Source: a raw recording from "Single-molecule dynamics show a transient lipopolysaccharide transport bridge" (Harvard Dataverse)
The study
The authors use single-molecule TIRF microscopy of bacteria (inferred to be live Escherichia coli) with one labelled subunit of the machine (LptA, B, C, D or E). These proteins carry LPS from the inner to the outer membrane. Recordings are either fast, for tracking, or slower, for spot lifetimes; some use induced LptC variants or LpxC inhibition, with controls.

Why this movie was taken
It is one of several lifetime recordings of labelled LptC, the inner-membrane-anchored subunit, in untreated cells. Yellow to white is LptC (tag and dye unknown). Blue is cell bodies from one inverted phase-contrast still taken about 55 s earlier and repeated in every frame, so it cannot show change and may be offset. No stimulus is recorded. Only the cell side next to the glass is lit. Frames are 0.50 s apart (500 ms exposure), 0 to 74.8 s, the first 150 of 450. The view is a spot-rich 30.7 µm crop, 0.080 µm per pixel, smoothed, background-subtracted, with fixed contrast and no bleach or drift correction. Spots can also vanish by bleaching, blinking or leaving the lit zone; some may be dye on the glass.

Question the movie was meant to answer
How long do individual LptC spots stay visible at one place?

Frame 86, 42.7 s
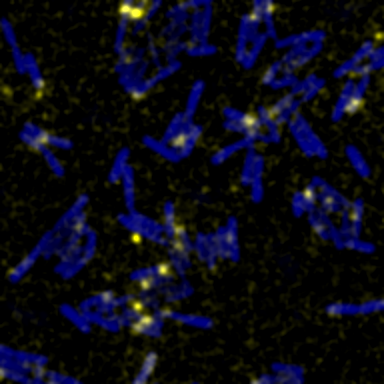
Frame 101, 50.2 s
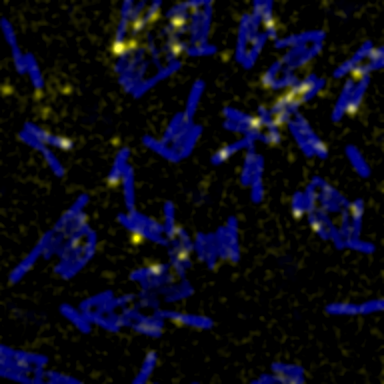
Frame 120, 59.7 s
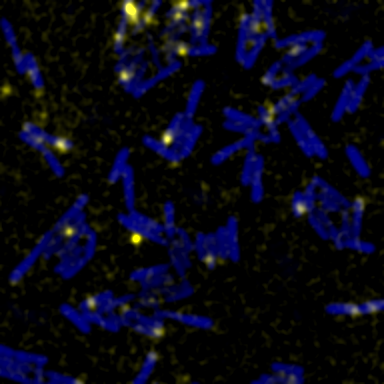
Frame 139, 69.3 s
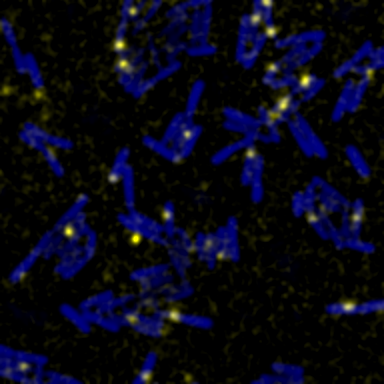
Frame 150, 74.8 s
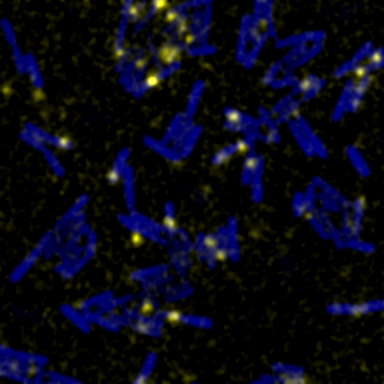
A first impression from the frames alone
An 18 s in-cell LptC hold that appears to end with a step along the cells. Seen: LptC stays within about 30 nm of one place from 52.7 to 70.3 s. That place is then dark, while a spot lies about 0.5 µm away, brightens and stretches, shifts about 0.6 µm further, and is gone by 74.8 s. Most in-cell stays last 0.5–1.5 s. Inference: LptC may leave a long-lived partner, possibly a bridge, and return to diffusion. The brightening implies at least one more molecule, so bleaching as a neighbour lit up could mimic the sequence.

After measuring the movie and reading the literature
One LptC spot parks, then apparently moves on
In one E. coli group, one spot of the LPS-transport protein LptC stayed put for about 16 seconds and was then replaced within half a second by a similar spot half a micrometre away that wandered off, but such endings were no commoner in the five LptC movies checked than chance neighbours would give.

The tests that would settle this come first. Single-dye identity across the step and the binding partner cannot be tested in these smoothed, clipped, one-colour, half-second frames. The test for a general hold-then-step behaviour came out against it: 2 of 29 clean LptC endings in five movies, against 1.74 expected by chance.

LptC anchors the machine that carries LPS to the outer membrane. If bridges are transient, as the source title states, LptC should sometimes stop, stay and move again. One spot appears to do this.

Seen (1 event): in frames 109-141, about 16.5 s, LptC sits at one place with 30 nm spread and no intensity step. It is the only one of 2,841 in-cell stays with 30 or more detections. The reader's first frames (106-108) are 150-225 nm off site and belong to a spot moving in. At frame 142 the site reads zero and a place 0.49 µm away, empty in the hold (9.5±12.5), reads 153, then 193 and 222. The brightening only regains hold level, so needs no second molecule before the stretched frame 145. The spot is followed for 7 frames.

Is it the same molecule? Of 7 clean endings in this movie, 1 was followed by a neighbour that lasted 7 frames, where about 0.10 were expected. That favours release, but the test was chosen after the event. Against it: the pooled null; 0.61 of hold volume at frame 142; earlier LptC at the displaced place in frames 30-37, a reuse seen for only 2.0% of in-cell detections; a faint spot back near the hold site at 148-149; and a glass control of 1 of 47 against 0.09 expected. Injected releases were recovered 17-31% of the time at D of 0.05-0.1 µm²/s, so occasional release is not excluded. I put release at 0.5, coincidence at 0.35.

Could processing make it? Smoothing and clipping blunt brightness comparisons, and half-second averaging hides how the step happened, but neither creates a spot half a micrometre away. Drift is excluded by steady off-cell spots. The excerpt is the first third of the recording, cropped, so later reuse of the site is unseen. The outline is one old still. Choosing the case by eye is the main bias.

Nearest opened paper: PMC8727689, bulk disassembly of the bridge when transport is compromised. The source could not be opened, so novelty is weak: one ordinary-looking LptC stay from lifetime data, with a possible release. Sparse label and faster frames would decide.

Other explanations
1. Coincidence: the held dye bleaches or blinks off as another labelled LptC appears nearby. About 0.35. For: pooled count equals chance (2 of 29 vs 1.74); second position used before; first displaced spot dimmer; faint spot back near the hold site at 148-149. Against: about 0.1 such 7-frame sequences expected over 7 ends in this movie; steady off-cell spots last up to 150 frames, so bleaching in 16 s is not forced.

2. More than one labelled molecule in the hold. About 0.12. For: hold amplitude 236 is about 1.75 times that of steady off-cell spots (115-136); volume falls at 142 and rises at 145. Against: no step within the hold (p 0.63 and 0.39), and other in-cell stays of 8 or more detections span amplitudes 93-368, so brightness does not count dyes here.

3. Dye on glass. About 0.01. Against: movement before and after; blue signal 51 versus 0-3 for the three longest off-cell spots.

4. Drift or cell movement. About 0.02. Against: off-cell spots stay within 24-38 nm. The single old outline cannot exclude local cell motion.

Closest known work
Nearest opened: PMC8727689 (passages). Same machine; says the Lpt bridge disassembles when transport is compromised and that blocking LPS synthesis leads to LptA and LptD degradation. Differs: bulk biochemistry, no single-molecule stays in the passages read. Left as new beside it: one apparent LptC release in an untreated cell.

PMC10842706 (source): tried, not openable. Same by title; release steps unknown. It probably covers the kind of event.

PMC9972910: opened; search for 'dynamic', 'transient', 'disassembl' gave no match. Abstract: LptC's role in joining LptB2FG to LptADE.

PMC12738788: opened at passages. P. aeruginosa LptB2FGC structures; nothing on dwell.

PMC13742822: opened, only 1,786 characters, no match. Docking structures.

PMC4276291: not opened, abstract opening only. Membrane-protein diffusion in live E. coli.

PMC6226389: not opened. Method for confinement/free switching.

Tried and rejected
- Loose count of new neighbours after stays showed an apparent excess (main, >=6 detections: 8 of 22 vs 2.29 expected; others similar). Not used: the link radius cuts slow movers into false ends, the off-cell class showed excess too, and for LptC it vanished once the site had to go dark.
- Darkness cut-offs 0.5 and 0.65: LptC 2 of 36 (2.1 expected) and 3 of 42 (2.4). LptB 4 of 13 vs 1.07 only at the loosest; cut-off dependent.
- Glass control: 1 of 47 vs 0.09 expected; the one case is in the LptB movie, where the glass label rests on local activity alone, so the control is not perfectly clean.
- Power: strict test recovers the target; injected releases were recovered 2%, 17%, 31%, 37% at D = 0.02, 0.05, 0.1, 0.2 µm²/s. The null excludes frequent fast releases, not slow or occasional ones.
- Reader's claim that brightening needs another molecule: rejected for frame 144, undecided for 145.
- Total light over the group: too noisy for conservation.
- My earlier statement that no spot remained nearby at frame 149 was wrong: a faint one lies near the hold site.

